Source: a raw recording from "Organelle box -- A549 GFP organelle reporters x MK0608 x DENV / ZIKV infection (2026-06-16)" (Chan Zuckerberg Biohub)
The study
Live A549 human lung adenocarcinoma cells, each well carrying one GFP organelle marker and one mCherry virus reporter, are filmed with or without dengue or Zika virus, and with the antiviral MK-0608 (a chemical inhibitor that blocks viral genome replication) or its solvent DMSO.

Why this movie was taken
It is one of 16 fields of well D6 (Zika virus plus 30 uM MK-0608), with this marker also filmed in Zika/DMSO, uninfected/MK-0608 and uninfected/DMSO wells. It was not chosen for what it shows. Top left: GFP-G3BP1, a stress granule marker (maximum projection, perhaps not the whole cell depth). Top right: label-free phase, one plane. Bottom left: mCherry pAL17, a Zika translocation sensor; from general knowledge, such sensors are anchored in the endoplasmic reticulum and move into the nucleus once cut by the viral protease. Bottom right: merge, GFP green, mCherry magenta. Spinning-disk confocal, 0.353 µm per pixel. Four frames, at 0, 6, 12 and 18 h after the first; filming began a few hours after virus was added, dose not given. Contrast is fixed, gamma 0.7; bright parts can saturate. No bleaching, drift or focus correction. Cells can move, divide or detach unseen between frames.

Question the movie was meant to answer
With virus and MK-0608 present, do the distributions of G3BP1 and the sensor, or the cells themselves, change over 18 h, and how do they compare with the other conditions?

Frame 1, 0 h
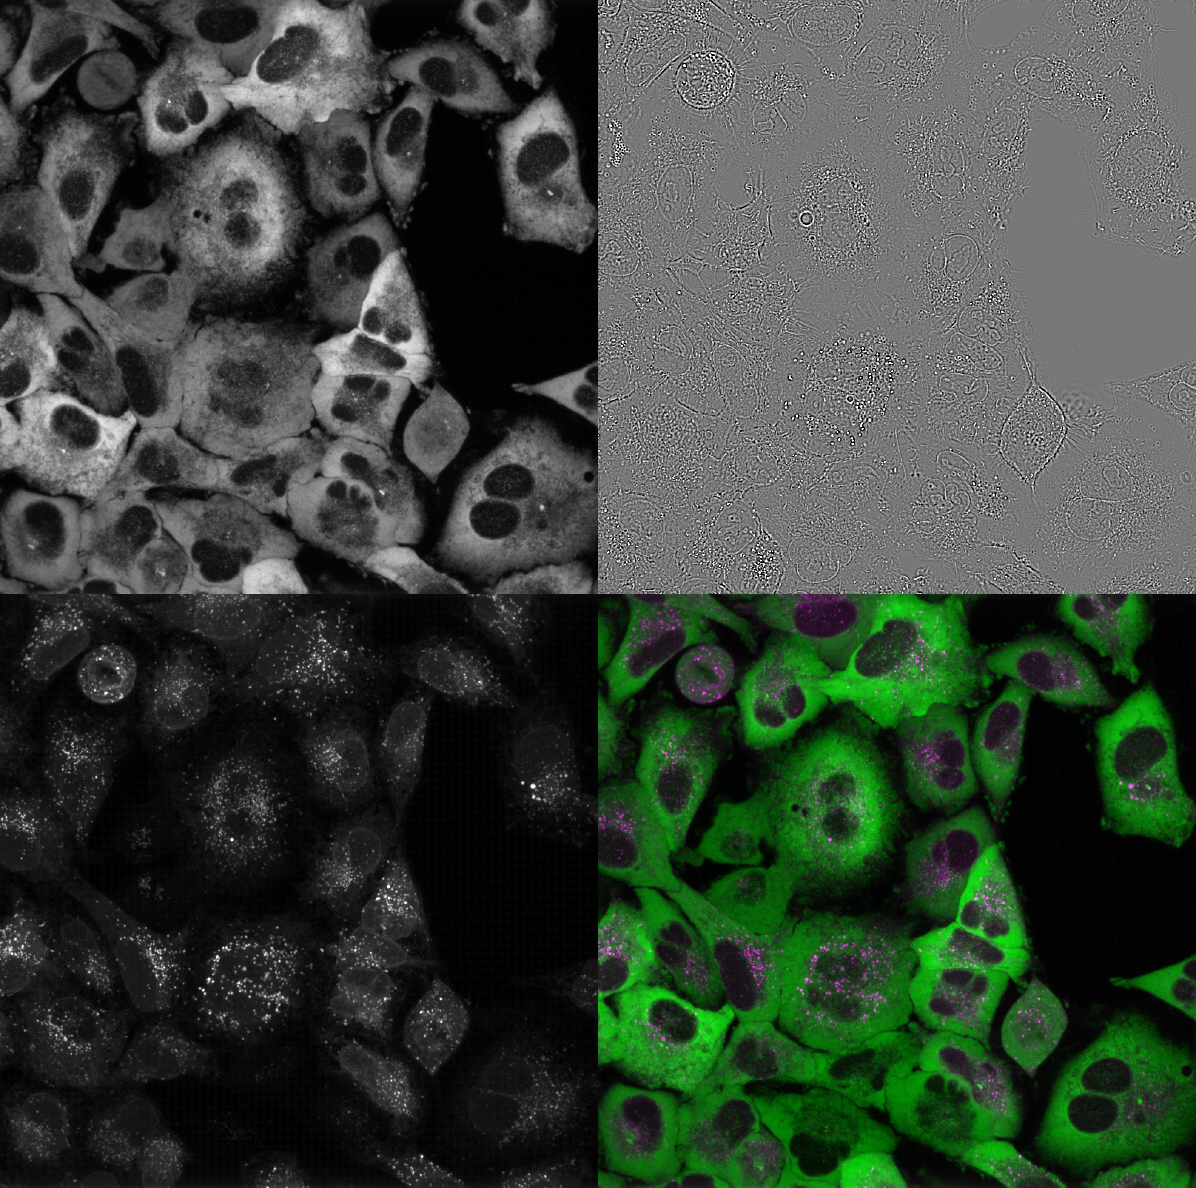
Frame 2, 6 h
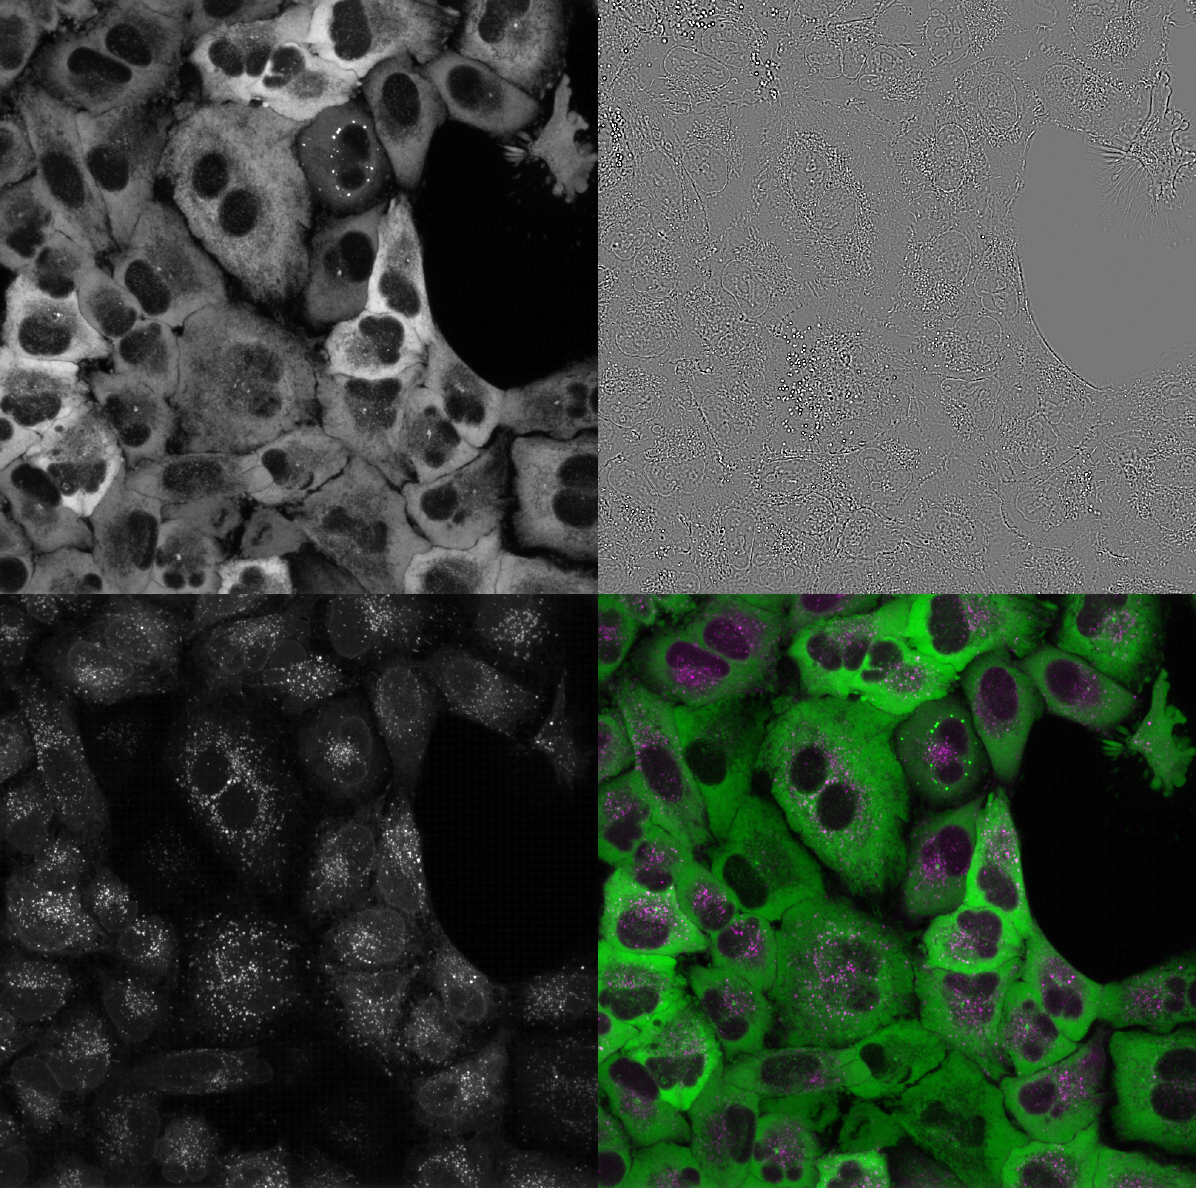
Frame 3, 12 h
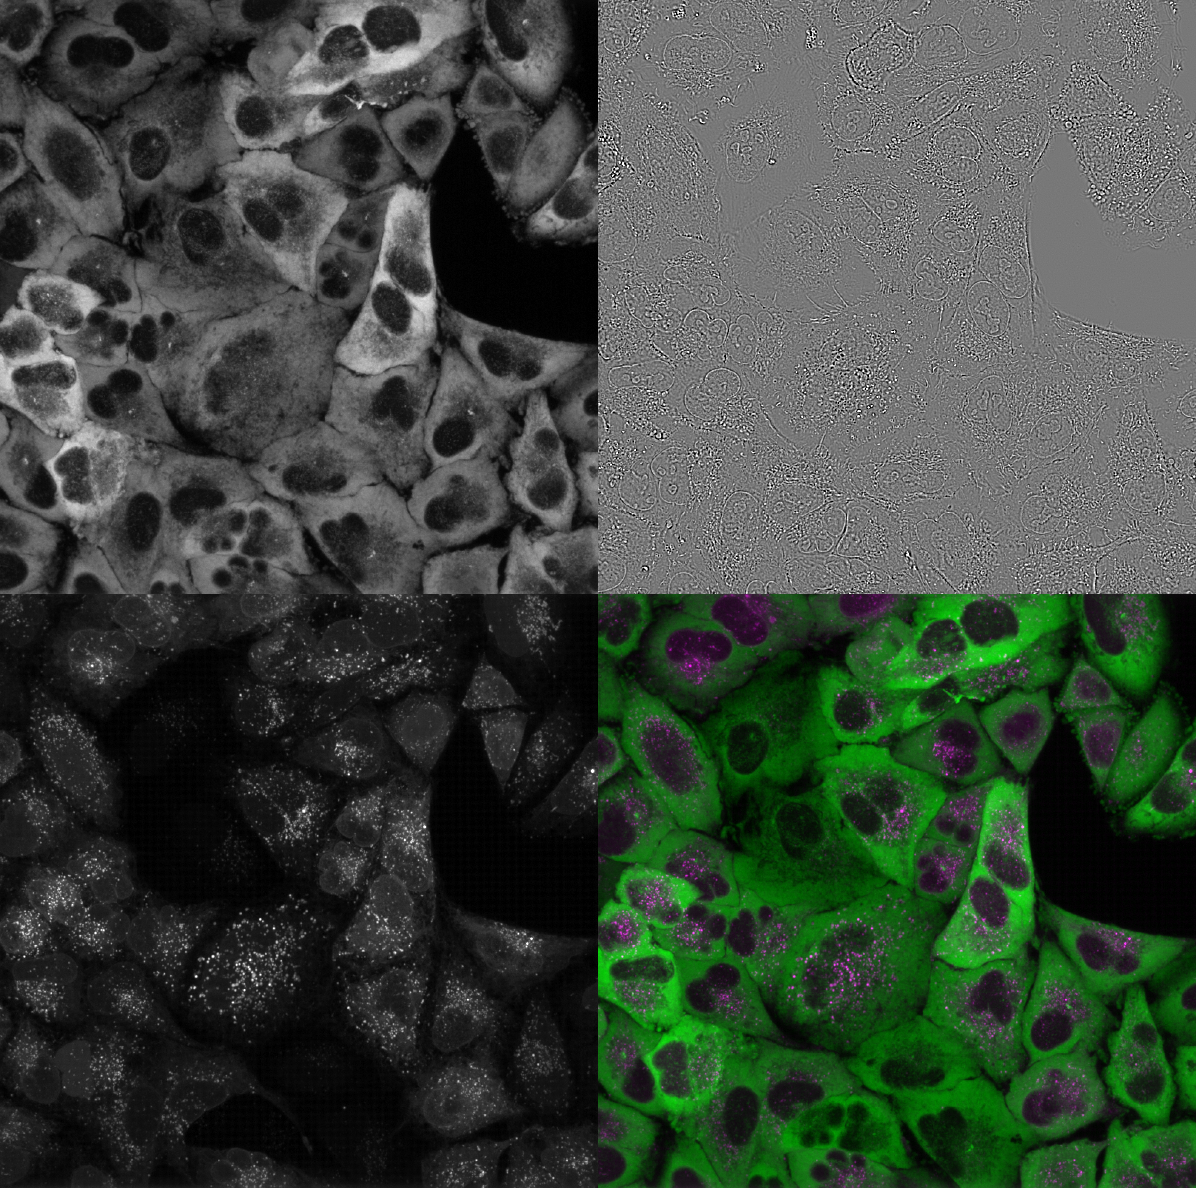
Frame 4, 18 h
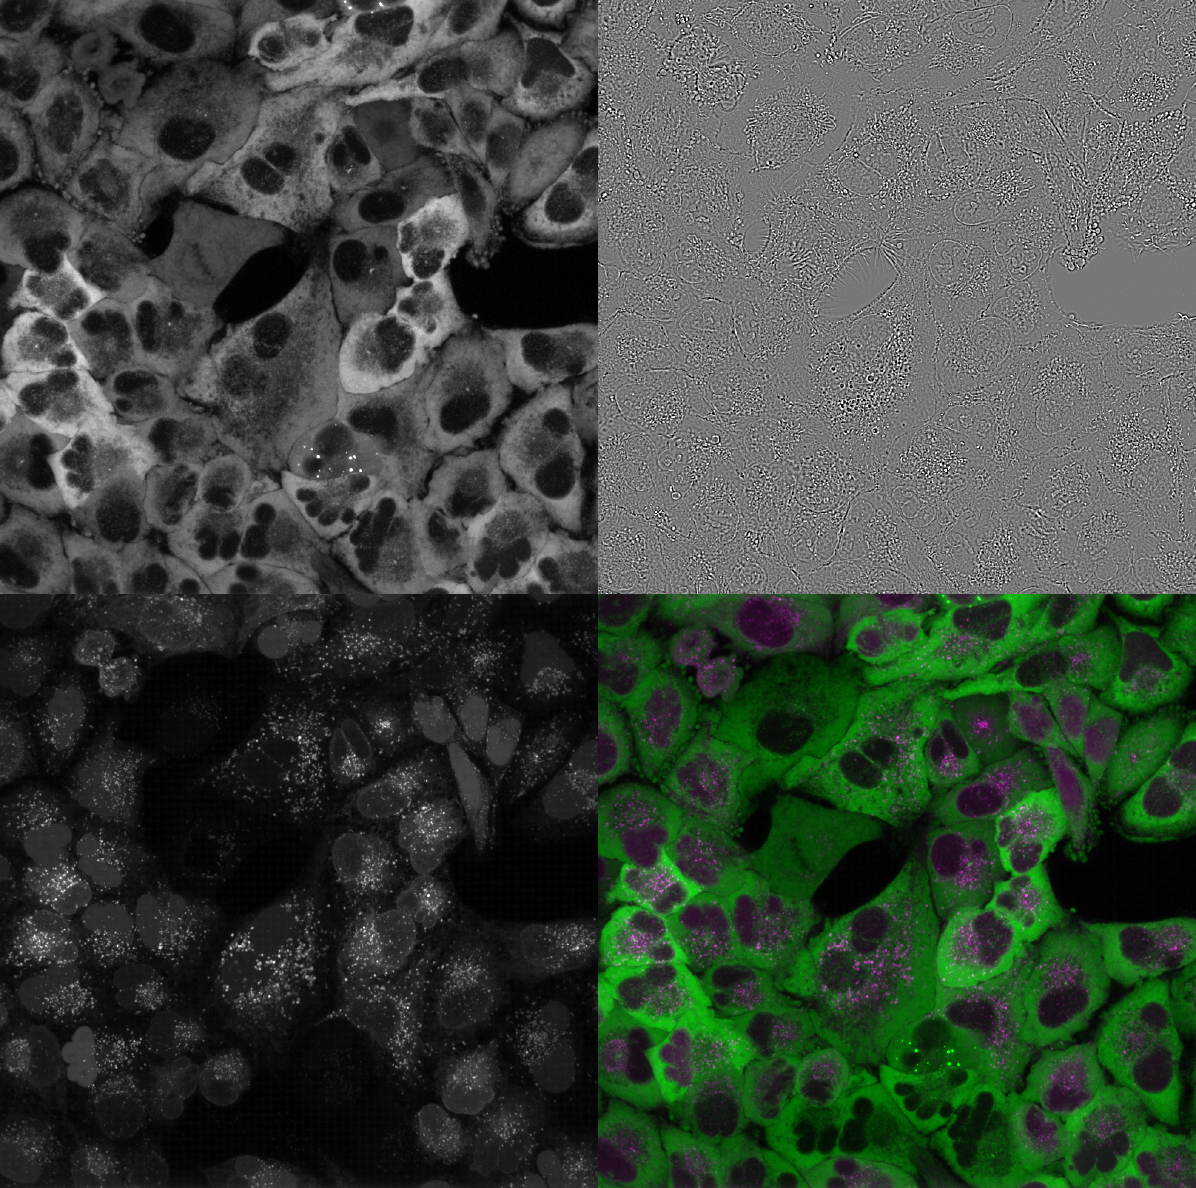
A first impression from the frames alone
One cell forms about fifteen G3BP1 foci that are gone six hours later. G3BP1 is diffuse in this cell at 0 h, gathered in compact foci around the nuclei at 6 h, and a likely match at 12 h is diffuse again. The foci appear before this nucleus shows sensor filling. This could be a transient stress response, for example to early viral RNA, that resolves as translation resumes. It could equally be a stress unrelated to virus. The return to diffuse G3BP1 depends on the cell being the same one.

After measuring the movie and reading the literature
Stress granules appear briefly in one drug-treated cell
In a Zika-exposed, drug-treated culture, one two-nucleus cell (1 of 1 cell that could be followed) carried about sixteen stress-granule-like spots at 6 hours but none 6 hours before or, in what is probably the same cell, 6 hours after; whether the virus caused them was not tested.

The tests that would show a viral cause, or show that these are stalled-mRNA granules, cannot be run here: no viral RNA or antigen stain, no eIF3, phospho-eIF2alpha or poly(A) RNA, no translation readout, no frames closer than 6 h, no z-stack.

What is seen is one cell. In the Zika plus MK-0608 well, a binucleate cell beside the gap has diffuse G3BP1 at 0 h, about sixteen compact foci at 6 h, and diffuse G3BP1 at 12 h. The foci stand 2.1-6.9 times above local cytoplasm, and diffuse signal goes 0.154, 0.115, 0.164. Fourteen of 16 are dim in mCherry, so they are not bleed-through. The maximum projection enhances spots and could miss some outside its depth, but would not confine bright foci to one cell.

From 0 to 6 h the cell is the same. From 6 to 12 h it probably is: position, nuclear pair, sensor cluster and neighbour agree. Against this, area and total GFP fall by a third. One episode is not oscillation, and transience was not shown in any of the five other movies.

Granule-bearing cells, whatever their duration, occur in 3 of 3 Zika fields and 0 of 3 uninfected fields, two of which had the drug. That is an association between single wells. At 6 h alone it is 1 of 3 against 0 of 3, which decides nothing. The uninhibited Zika field shows its burst only at 12 and 18 h (foci 15, 13, 169, 320), so the focal cell is early for a viral response.

The sensor also speaks against a simple viral reading. Three of 4 scorable granule cells under MK-0608 have filled nuclei (crude ratios 2.3-3.9), and one was already filling before its granules. The exception is the focal cell: 1.33, 1.11, 0.95, with no filling in a tentative 18 h match. So 'foci before filling', as the reader wrote, describes a filling that was not seen. I put a viral trigger at about 50%, incidental stress at about 40%.

In print, sporadically oscillating granules were described for dengue in Huh7 cells (quoted in PMC5225315), and Zika raises eIF2alpha phosphorylation in A549 cells after 12 h through PKR (PMC10653888). The record reports no result. What is left as new is one transient episode under an inhibitor without sensor cleavage: a new case of a known kind, resting on one cell. Frames every 10-30 minutes with an end-point stain for viral RNA would settle it.

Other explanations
(1) Incidental stress unrelated to virus (division history, crowding, medium, light): for - no sensor filling, single cell, early frame. Against - 0 granule cells in 12 uninfected frames, but a rare event could be missed in three fields. About 40%.
(2) MK-0608 itself: 0 of 2 uninfected MK-0608 fields, 8 frames. About 5%; a virus-drug interaction is not excluded.
(3) Two different cells, or the granule cell died or left: for - area and total GFP fall by a third, 6 h gap. Against - nuclear pair, sensor cluster and neighbour match. About 15-20% (overlaps the others).
(4) Projection or depth: foci still present at 12 h but outside the projected range. Not testable here; about 5%, since foci would all have to leave.
(5) Bleed-through or autofluorescent vesicles: 14 of 16 foci dim in red. Under 5%.
(6) Other G3BP1 condensates, for example RNase L-dependent bodies (abstract): GFP alone cannot separate them; about 10-15% as an identity question.

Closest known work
Nearest opened: PMC5225315 (passages): says the authors' earlier work found dengue induces 'few sporadically oscillating SGs' in Huh7, then found no eIF3B granules in dengue-infected Huh7. Same: sparse, transient flavivirus granules. Differs: dengue, Huh7, no inhibitor. It cites Ruggieri 2012 (PMC3873964, not opened; title). Left as new: one episode in an A549 cell of a Zika plus MK-0608 well, without sensor cleavage.
PMC10653888 (passages opened): Zika in A549 raises p-eIF2alpha after 12 h, peaking at 24 h, PKR-dependent; no granule movies in the passages read.
PMC6613768 (passages opened): Zika redistributes SG proteins and disrupts arsenite-induced granules; fixed cells, Huh7 for the parts read.
PMC11236161, PMC8857493 (abstracts only): flavivirus routes to granule suppression or disassembly. PMC13426940 (abstract only): SGs versus RNase L-dependent bodies.

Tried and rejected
A loose foci detector and a medium one counted edges, gaps and centrosome-like spots in every well, including uninfected; they do not discriminate and were dropped. The stricter one groups only 4 of about 16 foci in the focal cell, so it undercounts; its uninfected zeros were therefore also checked by eye. Its thresholds were chosen after seeing the cells. GFP conservation as an identity test failed (total falls a third). The automatic sensor ratio for the focal cell gave a tied 1.0 and was replaced by the drawn masks of; the D6_5 ratios come from the same crude method and are supported by eye only. The 18 h granule cell in the main field has almost no sensor (0.0084) and cannot be scored. Cell-by-cell tracking of granule loss in C6_5, and a per-cell denominator, were not done.

